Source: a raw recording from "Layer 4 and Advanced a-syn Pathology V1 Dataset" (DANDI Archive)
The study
Mice had alpha-synuclein preformed fibrils, which seed Lewy-like aggregates, injected into primary visual cortex (V1). Neuronal calcium was then imaged in vivo, in layer 4 at 3-6 months after injection and in another mouse line at a later stage. The files do not say whether this mouse received fibrils or was a control.

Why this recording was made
It is one of many runs collected to follow neuronal activity in V1, not chosen for its content, and may be uneventful. Live Scnn1a-Cre:GCaMP8s mouse 1086, 3 months after injection, two-photon imaging. GCaMP8s, mainly in layer 4 excitatory neurons, brightens when they fire; it does not label aggregates. The run is labelled DG, read as drifting gratings; stimulus times are not stored. Left: fluorescence. Right: same field, dF/F above each pixel's 30th percentile in this clip, 0% black to +53% white; fine speckle is noise and embossed edges are tissue motion. The clip is 0-59.6 s, 150 frames, each averaging 4 raw frames taken at 10 Hz (about 0.4 s per frame), an excerpt of a 1500-frame run. Frames were rigidly aligned; bleaching was not corrected. Scale and depth not recorded; orientation may be rotated or mirrored.

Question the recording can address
Which cells, if any, change in brightness during the run, when, and are any changes shared between cells?

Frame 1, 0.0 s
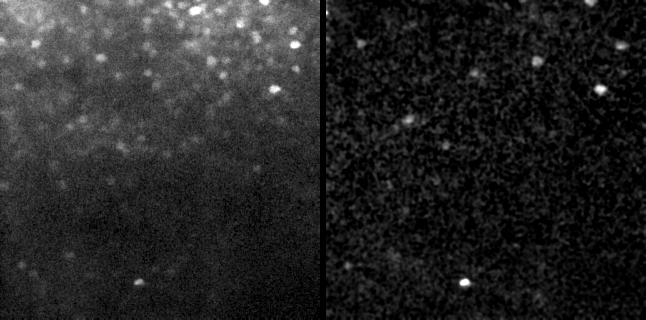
Layer 4 excitatory neurons are the main cortical targets of visual thalamus in V1: they combine thalamic input with recurrent excitation and local inhibition, then pass activity mainly to layer 2/3. When such a cell fires, calcium enters through voltage-gated channels and binds GCaMP8s, which brightens within tens of milliseconds and fades over several hundred, so each averaged frame here blends spikes from a short burst. In other mice, about 90% of layer 4 neurons respond to gratings, with modest orientation selectivity [PMC7092962], so different cells should be active at different moments. The study asks whether seeded alpha-synuclein pathology alters such activity, but this mouse's treatment is unknown and stimulus times are missing, so no response can be tied to a grating.

As the clip opens, the population is sparsely active. About ten scattered somata sit above their own low-activity level, two of them strongly and far apart, while most visible cells do not stand out from noise. Several of the brightest cells at the densely labelled edge show little dF/F, so their brightness probably reflects expression, focus or steady calcium rather than a current transient. In the close-up, a faint streak trails from one active soma, possibly a dendrite carrying calcium. The dim remainder of the field may reflect weaker labelling or poorer optical access, not silence. One frame cannot show whether these cells began firing together.

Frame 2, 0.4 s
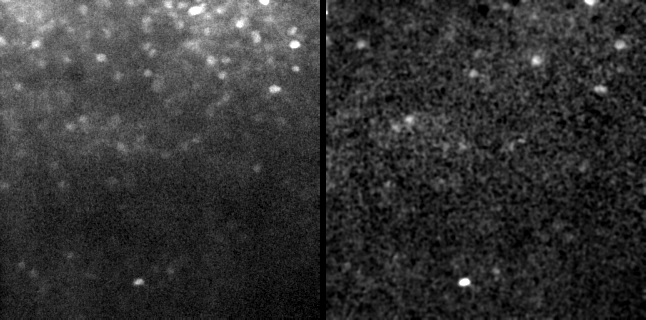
The active neurons are now diverging, which argues against one shared burst. The strongly active cell near the densely labelled edge falls from near-saturating to moderate dF/F within one frame, fast enough for GCaMP8s to be releasing calcium after firing stops, though a slight focus shift could contribute. The other strong cell, far across the field, stays bright, so it is probably still firing. Several other active somata persist, one slightly brighter, while a weaker one fades toward background and a few faint spots appear near the middle of the field.

Signal between the cells also rises by about 6% across the field. The brightest tissue gains roughly three times as much light as the dimmest, so the rise scales with labelling; stray screen light would add about the same amount everywhere. Shared activity in layer 4 dendrites and local axons is therefore the better reading, with axial motion still possible. The streak I called a possible dendrite now looks at least partly like a neighbouring soma, making that reading weaker.

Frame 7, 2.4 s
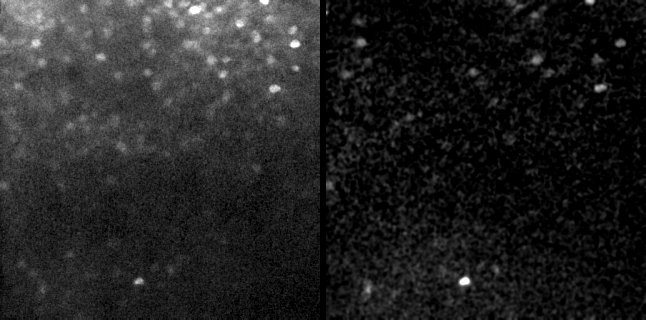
The active subset is turning over cell by cell. Two adjacent neurons mid-field stay raised together until about 0.8 s, then fade close to background by 2.4 s. Their joint decline could reflect shared input ending, though out-of-focus light can also couple such close somata. The edge cell that had fallen rebounds to strong dF/F at 1.2 s before declining to about half by 2.4 s, so its firing had only paused; another neuron on that edge peaks at 0.8 s. The isolated neuron far from the densely labelled edge stays strongly raised apart from a brief dip near 2.0 s. GCaMP8s normally fades within several hundred milliseconds, so this cell is probably still firing repeatedly. By 2.4 s a previously faded soma is raised again and a weak new signal appears in the sparsely labelled region.

Signal between the cells falls gradually, mostly through the upper and middle tissue, and persists more around the isolated neuron. That uneven, slow fall makes a simple step in screen light less likely; declining activity in neurites or slow axial drift both remain plausible.

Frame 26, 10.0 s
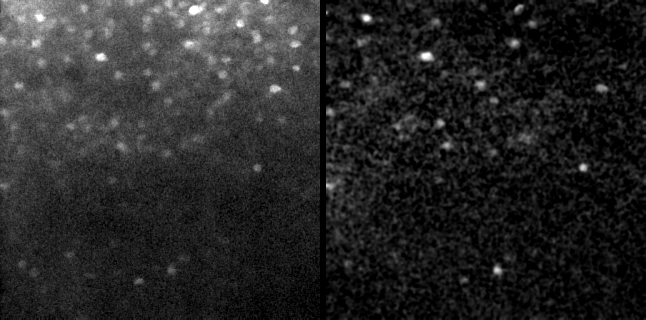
A different set of layer 4 neurons takes over. The isolated neuron stays strongly raised at most moments until 7.6 s, then falls close to its low level by 8.8 s, while a nearby soma brightens by 10.0 s. That fall, without a matching field-wide drop, favours a prolonged firing bout that has ended over a fixed focus offset. The bout was interrupted: the cell dims from 3.2 s, nearly loses its signal at 3.6 s and recovers by 4.4 s. The whole field dips at 3.6 s too, but only by about a tenth, whereas this cell loses far more, so it probably paused, with motion at most adding to the loss.

One neuron in the labelled tissue climbs from about 4.8 s to near saturation at 6.8-7.2 s, halves by 8.0 s and is strong again at 9.6-10.0 s. GCaMP8s rises and falls faster than this, so its firing probably built up, eased and resumed. Several scattered somata join between 8.8 and 10.0 s, as signal between cells also rises, mainly mid-field. Partly shared drive is plausible, but staggered onsets argue against one synchronous burst, and no grating can be assigned.

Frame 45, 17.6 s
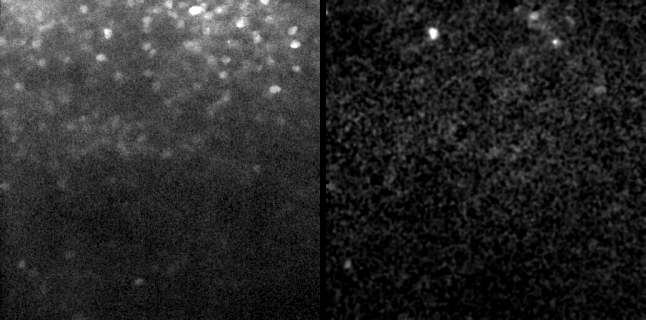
Layer 4 activity thins from a broadly shared bout to a few cells, and individual neurons leave on different schedules. The neuron strong at 10.0 s dips, then fires hardest at 12.0 s and again at 14.0 s before fading near its low level by 16.8-17.6 s. Such peaks, each outlasting GCaMP8s decay, suggest repeated bursts within one long bout that finally wound down.

A mid-field soma is strongly raised at 12.4 s amid a local glow. By 13.6 s it and close neighbours form a row of weaker somata, which fades by 15.2 s. Shared local input or recurrent excitation could link these cells, though out-of-focus light may mix their signals. As they quiet, another mid-field soma fires briefly at 15.6-16.0 s, and a soma in the densely labelled tissue rises from 16.0 s and becomes strongly active by 17.2-17.6 s, consistent with a new burst.

Signal between cells drops across the field at 11.2 and 15.2 s and rebounds each time. Displaced or crescent-shaped soma signals at 11.2 s favour motion there, so brief shared dips are weak evidence of network silence.

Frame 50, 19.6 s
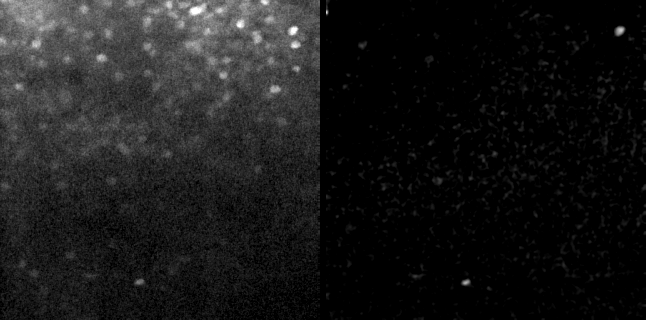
Activity passes from one small set of layer 4 neurons to another within about 2 s. The strongly active soma in the densely labelled tissue stays high until 18.0 s, then fades stepwise to near its low level by 19.6 s, as expected if its burst ended and GCaMP8s released calcium while firing tapered. A neighbour near the labelled edge also drops after 18.0 s.

As they decline, two widely separated neurons become active from about 18.4 s, one at the edge of the labelled tissue and one in the sparse region. Both are strong at 19.2 s and remain raised at 19.6 s. Their overlap could reflect shared drive or coincidence. A third, mid-field soma peaks at 19.2 s and is nearly gone one frame later, suggesting a single brief burst.

Signal between cells flickers, then collapses by 19.6 s even in weakly labelled tissue, but bright tissue loses about three times as much light as dim tissue, so removal of stray light cannot explain it. Reduced neurite activity or axial motion could, and the two persisting somata show that cell-specific firing probably continues.

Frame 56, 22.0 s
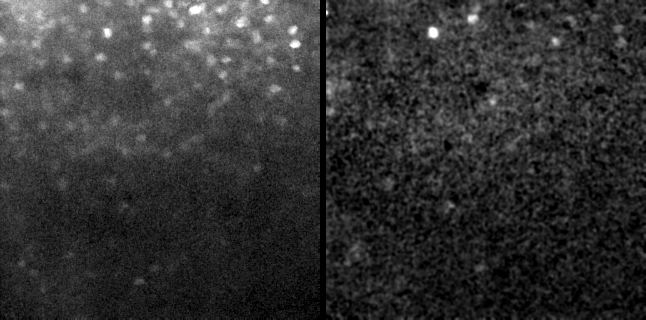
Layer 4 activity is handed to a new set of neurons. The pair that overlapped from 18.4 s now parts: the sparse-region neuron fades into background by about 21 s, while the one at the edge of the labelled tissue rallies at 20.4 s before tapering. These separate endings favour coincidental overlap or only partly shared drive.

A soma in the densely labelled tissue switches on at 20.8 s, nears saturation by 21.2 s and holds there to 22.0 s. GCaMP8s would normally fade noticeably in that time, so it is probably firing repeatedly. A close pair nearby rises almost with it, but one member drops out by 22.0 s. Two more somata join around 21.6 s. Such recruitment could reflect a new stimulus phase or local recurrent excitation.

Signal between cells returns first in part of the labelled and middle tissue, then nearly everywhere. The patchy start fits neurite activity or tilted axial drift, and the later spread is still strongest where labelling is brightest, as neurite activity would be and stray light would not.

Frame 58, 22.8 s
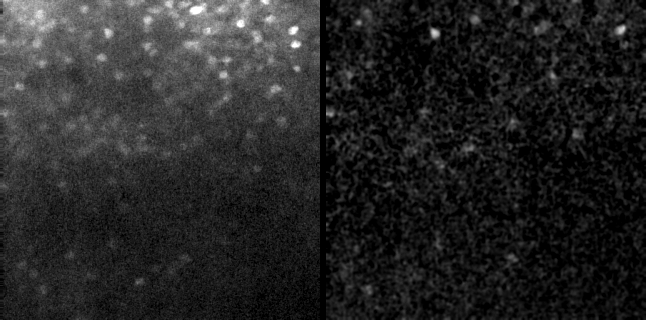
Firing in the latest active set is winding down as one neuron ramps up again. The soma in the densely labelled tissue stays near saturation to 22.4 s and is weaker but still clearly raised at 22.8 s, so its bout, now about 2 s long, is probably slowing rather than finished. Its neighbour, the surviving member of the close pair, fades further, and the mid-field soma raised at 22.0 s is lost by 22.4 s. Meanwhile the neuron at the far labelled edge, which had rallied at 20.4 s and then tapered, climbs over both frames. Its rise against falling surroundings favours renewed firing of its own over shared light.

Signal between cells falls in two steps to less than half by 22.8 s, when several faint somata emerge mid-field and in the sparse region. These could be weak new firing, but an oblique mid-field process also vanishes, another becomes clearer in sparse tissue, and somata shift slightly. A small change of focal plane therefore probably contributes to both the fall and the faint newcomers.

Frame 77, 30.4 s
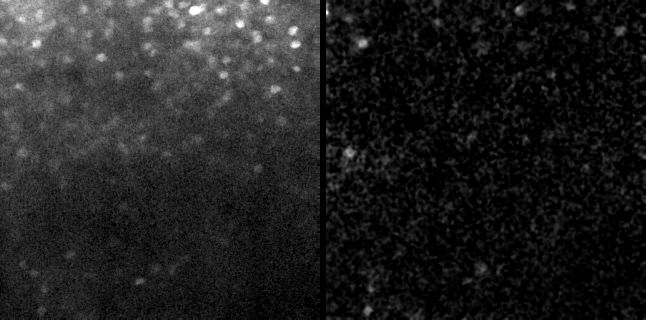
Layer 4 keeps rotating through small sets of neurons. The two leading cells at 22.8 s, including the one still climbing, are near their low levels by 24.0 s, so both bouts have ended. From 24.4 s the isolated sparse-region neuron that opened the clip fires again, strongest at 24.4-24.8 s and weakening through 26.4 s. A soma in the densely labelled tissue is strong from 24.8 to 25.6 s, outlasting a single GCaMP8s decay, so it probably fired a short burst. Two close sparse-region somata are raised at 26.4, 29.2 and 30.4 s; the brighter member switches, suggesting partly separate firing. Another soma near the edge peaks at 29.2 s, and by 30.4 s two more have joined, while the neuron far along the labelled edge is modestly raised again.

At 28.0 s nearly all dF/F collapses, even in weakly labelled tissue, then rebounds by 29.2 s, most in labelled tissue. Resting somata dim with the tissue around them, so their contrast is largely kept and the focus has probably not moved far. Reduced, then renewed neurite activity fits the stronger rebound in labelled tissue. One bright edge soma stays dark amid it, as a neuron not firing would. The collapse alone remains weak evidence of network silence.

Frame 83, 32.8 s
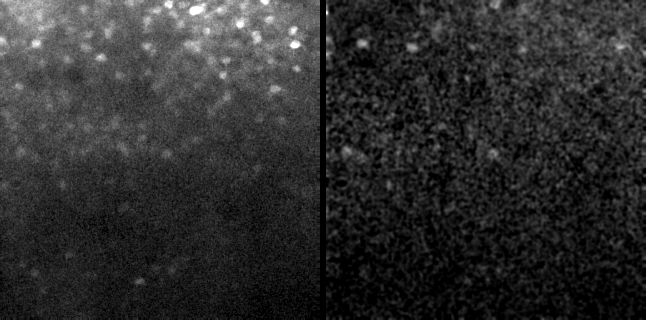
Layer 4 activity now shows two sustained bouts outlasting a shared dip. The soma in the densely labelled tissue that had joined by 30.4 s is strongest from 30.8 to 31.6 s, then weakens but stays raised at 32.8 s. GCaMP8s would have faded sooner, so it probably kept firing at a falling rate. A mid-field neuron follows a similar but weaker course, while the two close sparse-region somata fade by 31.6 s, so the active cells are again leaving separately.

Signal between cells falls in the labelled tissue first and nearly everywhere by 32.0 s. Yet two mid-field somata emerge then, favouring cell-specific firing or a small focus shift over shared light. A bright neuron at the far labelled edge joins at 32.4 s as its neighbour, raised earlier, becomes less prominent.

By 32.8 s intercellular signal surges, by about 16% in the brightest tissue and 9% in the dimmest. A rise that scales with labelling fits renewed neurite activity; axial motion remains possible, whereas stray light would raise dim tissue proportionally more.

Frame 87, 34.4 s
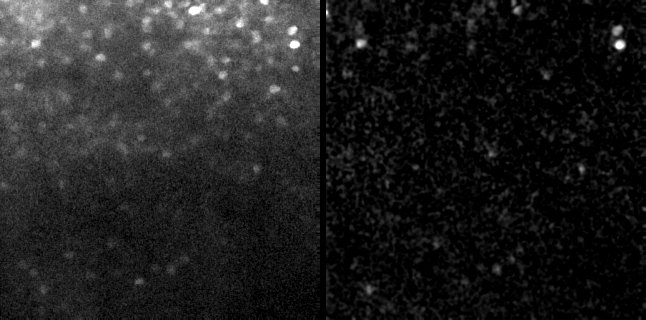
A neuron at the far labelled edge enters a strong firing bout as the surrounding network signal ebbs. Only modestly raised through 33.2 s, it jumps to near-saturating dF/F at 33.6 s and holds there to 34.4 s. GCaMP8s would normally fade noticeably over that time, so spiking probably continues. A thin streak beside it lasts one frame, making brief motion smear at least as likely as a calcium-filled dendrite. Its close neighbour brightens only at 34.4 s; delayed recruitment or separate input could explain the lag.

The soma in the densely labelled tissue that peaked near 31 s strengthens again, suggesting its bout has resumed rather than tapered out. A mid-field neuron peaks at 33.6 s and then fades, while one in sparser tissue appears at 34.0 s and persists.

Signal between cells falls stepwise across the field and nearly collapses by 34.4 s. The strong somata rise against that fall, so shared light cannot explain them; the faint late newcomers could still reflect a small focus shift.

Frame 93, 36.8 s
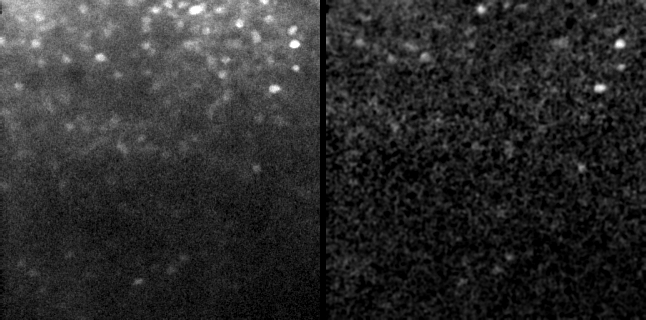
Layer 4 activity regroups around the far labelled edge while firing elsewhere winds down. The neuron there weakens between 34.8 and 36.0 s, then recovers to strong dF/F, so its bout, now over 3 s long, probably consists of repeated bursts. Its close neighbour fades by 36.0 s, but a third soma in this group climbs from 35.2 s to a strong, sustained signal by 36.4 s, and a fourth joins briefly. Shared input or recurrent excitation could recruit them, but their staggered timing argues against one synchronous burst.

In the densely labelled tissue, the soma whose bout had resumed tapers to a weak signal by 36.4 s. A separate neuron there peaks at 35.2 s, when signal between cells is very low, favouring its own brief burst over shared light. Another there climbs from 36.0 s and is strong by 36.8 s.

Intercellular signal bottoms out at 35.6 s, then climbs across the field, by about 12% in the brightest tissue and 7% in the dimmest. That gradient fits renewed neurite activity better than stray light. No soma drops clearly below its resting level amid the rise, so the frames give little sign of a focus shift.

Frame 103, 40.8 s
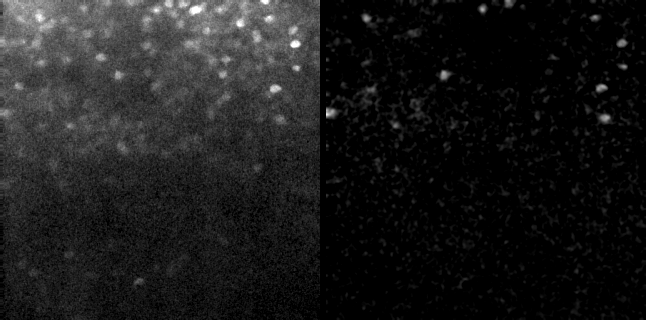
Firing within the far labelled-edge group shifts from one neuron to another. The two cells strong at 36.8 s part: one holds through 38.0 s, then drops by 38.4 s to about half and stays moderately raised, while the other drops briefly at 38.0-38.4 s, rebounds to near saturation from 38.8 to 40.0 s and is moderate by 40.8 s. GCaMP8s would fade over that time, so the rebound probably reflects renewed bursts, although distorted somata at 38.8 s show motion. A third cell just beyond them emerges weakly at 38.0 s and peaks at 40.0 s. Its lag fits recruitment by local excitation or separate input.

Several mid-field somata are raised together at 39.2-39.6 s and mostly fade by 40.8 s, perhaps a shared brief input. One soma in the labelled tissue then stands out clearly from 40.4 s; another at the field border may partly have shifted into view.

Signal between cells nearly vanishes by 40.8 s, even in weakly labelled tissue. Quieter neurites or axial motion could contribute; the larger loss of light where labelling is brighter argues against stray light. The persistent somata argue against complete network silence.

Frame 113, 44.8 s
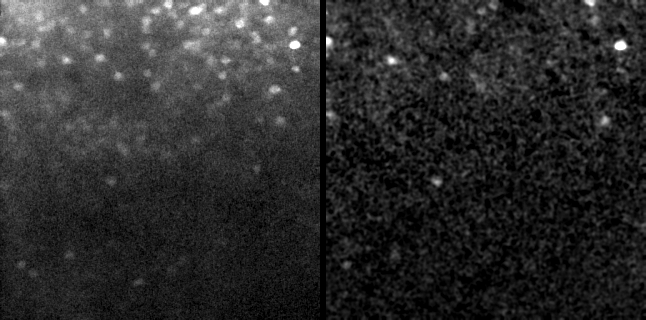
Layer 4 adds a new trio of active neurons while two established bouts flicker and then part. The soma that stood out in the labelled tissue at 40.8 s and a distant one at the far labelled edge both strengthen to 42.0 s, weaken by 42.8 s and rebound by 43.6 s. Shared drive is possible, but a small focus shift could contribute to the dip, since a sparse-region soma and another near the edge stand out just then. The sparse one fades by 44.0 s, consistent with a brief burst. By 44.8 s the edge neuron is near saturation while its distant partner is weaker but still raised, so their firing has separated.

At 44.0 s two somata in the labelled tissue, one already faintly raised, become strong together, and a mid-field soma joins weakly. Shared input could recruit them; the dark surroundings rule out a light step. All three persist at 44.8 s, suggesting continued firing.

Signal between cells rises briefly at 42.0 s and again at 44.8 s. Both rises are larger where labelling is brighter, by 8% against 3% and then 13% against 9%, which favours neurite activity over stray light; axial motion remains possible.

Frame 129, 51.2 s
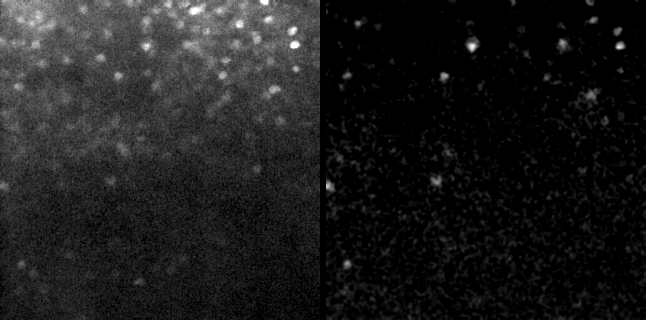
One neuron at the far labelled edge sustains the longest bout yet while cells around it join. It stays near saturation to 50.0 s and is still clearly raised at 51.2 s, so spiking probably recurs throughout. Its immediate neighbour becomes strong at 46.8 s, together with another soma in the labelled tissue nearby that stays strong to about 50 s. A soma on the other side follows at 47.6-48.0 s, and one farther along rises from 48.0 s and peaks at 48.8 s. This near-stepwise order fits partly shared input or local recruitment better than one synchronous burst. A thin process at 46.0 s may be a calcium-filled dendrite, though motion smear remains possible.

The recent trio does not last: two members are weak by 46.0 s, while the third is still clearly raised then and tapers by about 47 s. The mid-field member returns from 49.6 s. A soma in the labelled tissue peaks at 50.0 s, and another is strong from 50.8 s.

Signal between cells almost vanishes at 51.2 s, even in weakly labelled tissue, while one active soma becomes diffuse and displaced. Motion therefore probably contributes, so this is not clear network silence.

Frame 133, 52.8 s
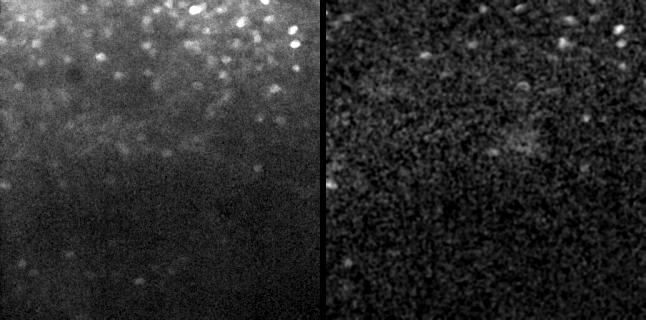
Firing at the far labelled edge regroups after a lull. Two adjacent neurons there, probably including the long-bout cell, weaken at 51.6 s and approach saturation together at 52.4 s; one stays strong at 52.8 s as the other drops to moderate, and a third nearby joins weakly. Shared excitation could restart them together, with separate firing afterward. Another soma in this labelled region strengthens by 52.8 s.

The soma strong at 51.2 s in labelled tissue rebounds at 52.4 s, then weakens. Its neighbour tapers away, and the mid-field soma is lost by 52.4 s. A different labelled-tissue soma appears at 52.4 s and persists, consistent with a new burst.

Signal between cells is lowest from 51.6 to 52.0 s, then rises mid-field and nearly everywhere by 52.8 s. The local mid-field glow fits renewed neurite activity, and so does the wider rise, which is about twice as large in proportion in the brightest tissue as in the dimmest; axial motion could add to it. A crescent-shaped soma signal at 52.8 s supports some motion, so the faint newcomers then are uncertain.

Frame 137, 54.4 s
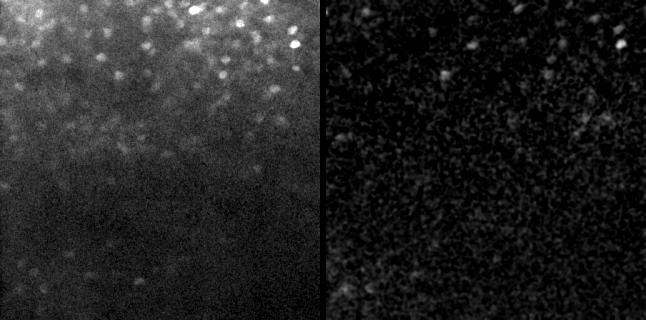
Firing at the far labelled edge switches between neighbours. The cell that stayed strong at 52.8 s weakens by 53.6 s, while its adjacent partner, only moderate until then, becomes strong at 54.0 s and holds to 54.4 s. This staggered renewal fits separate bursts following partly shared excitation better than continued joint firing.

Another neuron at the dense edge peaks at 53.6 s and fades by 54.4 s, consistent with a brief burst. In the labelled tissue, one soma strengthens over about 1 s as a nearby soma stays raised, whereas a third is lost by 53.2 s. The crescent-shaped signal becomes a compact soma at 53.6-54.0 s before fading, so that cell probably was active, with motion distorting its outline at first.

The mid-field glow and wider intercellular signal fall to less than half by 53.6 s and remain low. Brighter tissue loses more, so neurites may have quietened, though axial motion remains possible; neurons strengthening against this dark background argue for cell-specific firing.

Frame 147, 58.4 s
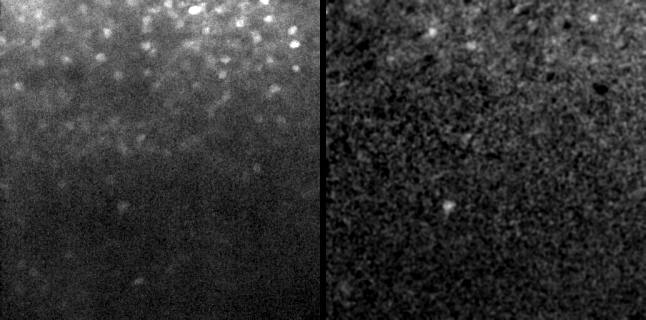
Firing at the far labelled edge moves between neighbours again. The cell strong at 54.4 s falls to weak dF/F by 55.2 s, returns near saturation at 56.0-56.8 s, then tapers into the background by 58.4 s. GCaMP8s would not rise again without renewed calcium entry, so this was probably a second burst, though a flattened outline at 56.4 s shows some motion. A nearby soma is strong at 55.2 s, weaker at 56.0-56.4 s and strong again from 56.8 s through 58.4 s. The two are out of step before 56.8 s but strong together then, so their drive is at most partly separate.

In labelled tissue, one soma peaks at 55.2 s and fades as another joins by 56.4 s and remains raised.

Intercellular signal bottoms out around 55.6-56.4 s, jumps at 56.8 s and surges everywhere by 58.4 s, by about 17% in the brightest tissue and 10% in the dimmest, as renewed neurite activity would. Only one edge soma lies clearly below its baseline then; a few others simply do not join the rise, as silent cells would not. A sparse-region soma becomes strong within one frame at 58.4 s, most simply a new burst, though a focus shift cannot be excluded.

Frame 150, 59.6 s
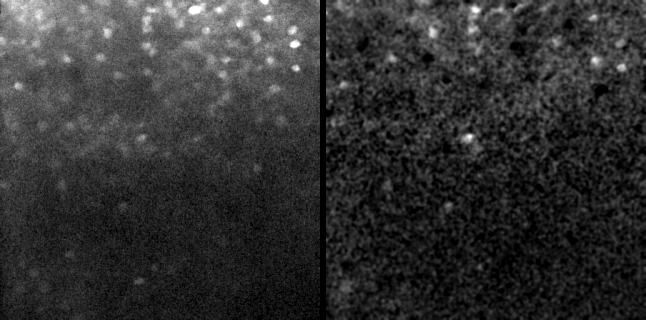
A final small set of layer 4 neurons becomes active as the sparse-region cell winds down. That soma stays strong to 58.8 s, weakens by 59.2 s and is still faintly raised at 59.6 s, as expected if its burst ended and GCaMP8s released calcium. Resting somata keep their contrast against the tissue around them through this interval, so the focal plane has probably not moved much, which favours real firing over the focus shift I raised earlier.

In labelled tissue, one soma peaks at 58.8 s and stays raised, and another joins then and strengthens by 59.2 s. Two near the far labelled edge follow from 59.2 s, and a mid-field soma jumps from weak to strong at 59.6 s. These staggered starts fit separate or only partly shared drive.

Intercellular signal reaches its highest level of the clip at 58.8 s, strongest in labelled tissue, then eases but is still well raised at 59.6 s. Neurite activity is the likeliest source, with motion possible. Several labelled somata stay dark amid it, clearest in the edge cell that was strong at 0.0 s. That cell fired for much of the clip, so its baseline includes activity and silence alone can put it below. The clip ends with individual neurons firing above a shared rise, not one synchronized population.

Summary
Layer 4 excitatory neurons combine thalamic input with recurrent excitation and local inhibition. Spiking admits calcium, brightening GCaMP8s; averaged frames merge spikes into bouts. Throughout, a small, changing subset was active, typically about seven somata at once. At 0.0 s about ten scattered somata were raised, including an isolated neuron in sparse tissue that stayed raised, with a pause near 3.6 s, until about 7.6 s and fired again at 18.4-20.0 and 24.4-26.4 s. Other sets followed around 10-12, 21 and 25-31 s. From 33.6 s, neighbouring neurons at the far labelled edge fired in overlapping, staggered bouts; one stayed strong from about 43.6 to 50.8 s. New somata joined at 58.8-59.6 s.

Signal between cells rose and fell repeatedly, with a rhythm near 4 s. The changes were larger where labelling was brighter, so stray screen light cannot explain them; activity in dendrites and axons is the likeliest source, with some axial motion. The signal peaked at 58.8 s and was still raised at 59.6 s.

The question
The movie answers this partly. It clearly shows that scattered individual neurons change brightness at different times: the raised sets differ at 0.0, 19.6, 32.8, 51.2 and 59.6 s, and at 19.6 and 51.2 s somata stand out against nearly dark surroundings, which excludes a light change for those cells. Some changes are shared: a close pair rose near 21 s, a trio at 44.0 s and two neighbours at 52.4 s, but most then parted. The field-wide signal is also shared, and about a fifth of the active somata (19 of 91) carry the same 4 s rhythm beyond the tissue around them, against none to two at neighbouring rhythms. That points to common drive at a regular interval. Without stimulus times it cannot be matched to gratings, and motion accompanies some changes. Orientation tuning and any synuclein effect cannot be judged.

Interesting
First, the 4 s rhythm probably follows the stimulus. It holds 42% of the field-wide fluctuation here and recurs in a second grating run from this mouse (22%) and in one from another mouse (24%), but a spontaneous run from this mouse, a month later, shows 3%. Two further grating runs show no clear field-wide rhythm. In other mice, surrounding neuropil responds to gratings more reliably than individual cells do [PMC5519560]. Confidence is moderate; an arousal or motion rhythm tied to trials is the alternative. Stimulus times and eye and running records would test it.

Second, some neurons stay bright for seconds, far longer than GCaMP8s decay. This could mean repeated bursting or slow calcium clearance. I am confident of the duration, moderately of repeated firing. Unaveraged frames and targeted electrical recording would test it.

Third, far-edge neighbours sometimes hand over, as at 38-40 and 52-54 s, but across the clip they do not alternate more than chance from second to second; several pairs rise together instead. Shared input or similar tuning could explain this; confidence is low, since a minute holds few bouts. Neuropil-subtracted traces from all 1500 frames, then optogenetic stimulation of single cells, would test it.

